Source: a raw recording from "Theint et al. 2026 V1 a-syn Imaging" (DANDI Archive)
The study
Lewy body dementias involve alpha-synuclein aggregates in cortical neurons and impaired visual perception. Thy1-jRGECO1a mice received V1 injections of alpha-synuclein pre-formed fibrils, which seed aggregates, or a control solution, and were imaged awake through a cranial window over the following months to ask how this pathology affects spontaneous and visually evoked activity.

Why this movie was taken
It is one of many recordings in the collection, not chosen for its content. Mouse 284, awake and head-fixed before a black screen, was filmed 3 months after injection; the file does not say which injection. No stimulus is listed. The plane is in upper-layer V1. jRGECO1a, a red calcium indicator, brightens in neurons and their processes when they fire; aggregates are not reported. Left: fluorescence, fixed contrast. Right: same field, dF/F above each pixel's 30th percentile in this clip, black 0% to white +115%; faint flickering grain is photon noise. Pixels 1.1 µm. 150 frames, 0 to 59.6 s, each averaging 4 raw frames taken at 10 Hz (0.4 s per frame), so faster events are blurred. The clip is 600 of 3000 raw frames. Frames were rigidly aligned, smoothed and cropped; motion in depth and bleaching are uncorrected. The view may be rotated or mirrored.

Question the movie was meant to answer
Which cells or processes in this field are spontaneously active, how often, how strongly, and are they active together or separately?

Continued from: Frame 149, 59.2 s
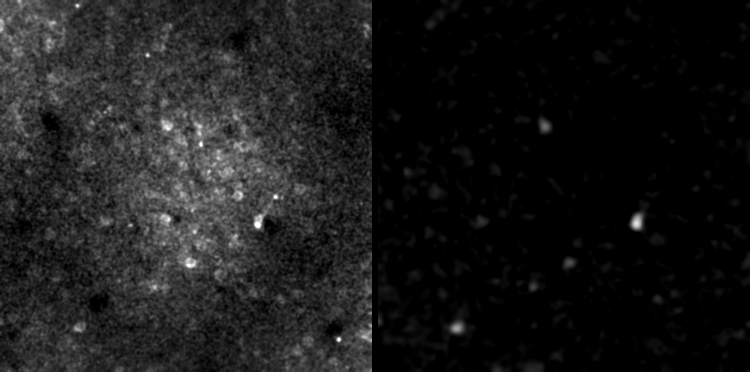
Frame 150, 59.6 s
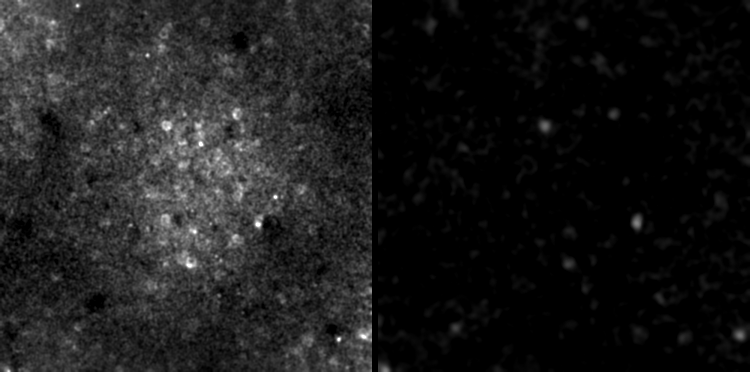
The clip ends with recent discharges fading and only modest new firing. The lower-left soma loses most of its signal within one frame, and the vessel-side neuron falls by nearly half, as expected of calcium clearance after brief spiking. The upper-cluster soma and a weaker lower-cluster cell hold nearly steady, so a few spikes were probably added. A soma at the lower right edge brightens moderately, with a weaker one at the cluster's upper edge.

The thin process beside the vessel fades in step with its soma, while the bright speck at its end, probably indicator that does not report calcium, persists. That supports transient dendritic calcium, though one small process close to the noise cannot settle it.

Over the minute, firing was mostly sparse and staggered. Two adjacent neurons at the cluster's lower right burst repeatedly and largely independently, while small groups of cells 80–260 µm apart repeatedly became active together. Without the injection identity or a control, none of this can be attributed to alpha-synuclein.

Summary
In awake upper-layer V1, labelled neurons, probably mostly pyramidal, spike on recurrent input even before a black screen. Each discharge admits calcium, which brightens jRGECO1a until pumps and buffers clear it. Here firing was sparse, with usually two or three of about fifty active sites raised at once. Two neighbours at the cluster's lower right dominated. The ring-shaped one fired about twelve short bouts from 2.0 to 53.2 s. The vessel-side one fired at 4.8, 13.2–14.8, 16.0–16.4, 20.4–21.2 and 26.4–27.6 s, was raised in every frame from 29.2 to 37.6 s, then fired again at 56.4 and 58.8–59.6 s. They are only about 30 µm apart but largely independent. Distant cells instead fired together: the soma left of the lower cluster, the lower-right-corner neuron and the cell below and right of the cluster at 12.4, 14.0, 21.6, 24.4–25.6 and 38.4 s. A right-side neuron burst at 56.8–57.6 s. Strong signals usually rose within one frame and, once spiking stopped, more than halved in the next, as fast jRGECO1a clearance predicts.

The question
Scattered somata are spontaneously active; about fifty sites reach +55% or more at least once. Most brighten briefly a few times, while a few repeat firers reach the +115% display ceiling, so their true peaks are unknown. The vessel-side neuron exceeded +40% in 30% of frames. Cells fire mostly separately, immediate neighbours included, but co-activation exceeds chance: eleven well-separated pairs correlate above 0.5, against about 0.4 expected when traces are shifted in time. Activity in processes is seen only tentatively, in one thin process beside the vessel that brightens with its neuron; the beaded process shows no clear activity. Frames average 0.4 s, so spike counts and fine synchrony remain unresolved, and small depth shifts may mimic weak events. Alpha-synuclein effects cannot be judged.

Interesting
1. The vessel-side neuron is unusually active, especially at 29.2–37.6 s. The most active site reached +40% in only 11–13% of frames in one-minute clips from another session of this mouse and from a second mouse, whose injections are also unknown. This could be the skewed firing typical of cortex, or heightened excitability. I am confident of the activity, not its cause. Compare event rates across all 3000 frames and with known control mice, then patch the cell or stain for aggregates.

2. The soma left of the lower cluster and the lower-right-corner neuron, about 260 µm apart, rise and dip nearly in step (correlation 0.81). A second set of three left-side somata fired together at 13.2 and 26.4–26.8 s, both times as the vessel-side neuron began to burst. Such ensembles are known in spontaneous V1 activity [PMC8376248]. Confidence in the co-activation is moderate: one minute is short, and silent structures differ slightly when the first group is active. Test it in the full recording with motion-matched controls, then by single-cell photostimulation.

3. Neuropil brightens in regional patches (upper field at 2.8 s, lower left at 13.2 and 38.4 s) but dims almost uniformly, together with silent rings, at 54.0 and 59.2 s. The patches may be local input; the uniform dimming suits blood volume or movement better. The changes are fairly certain, their causes are not. Record running, pupil and a calcium-insensitive fluorophore, with fast multi-plane imaging.

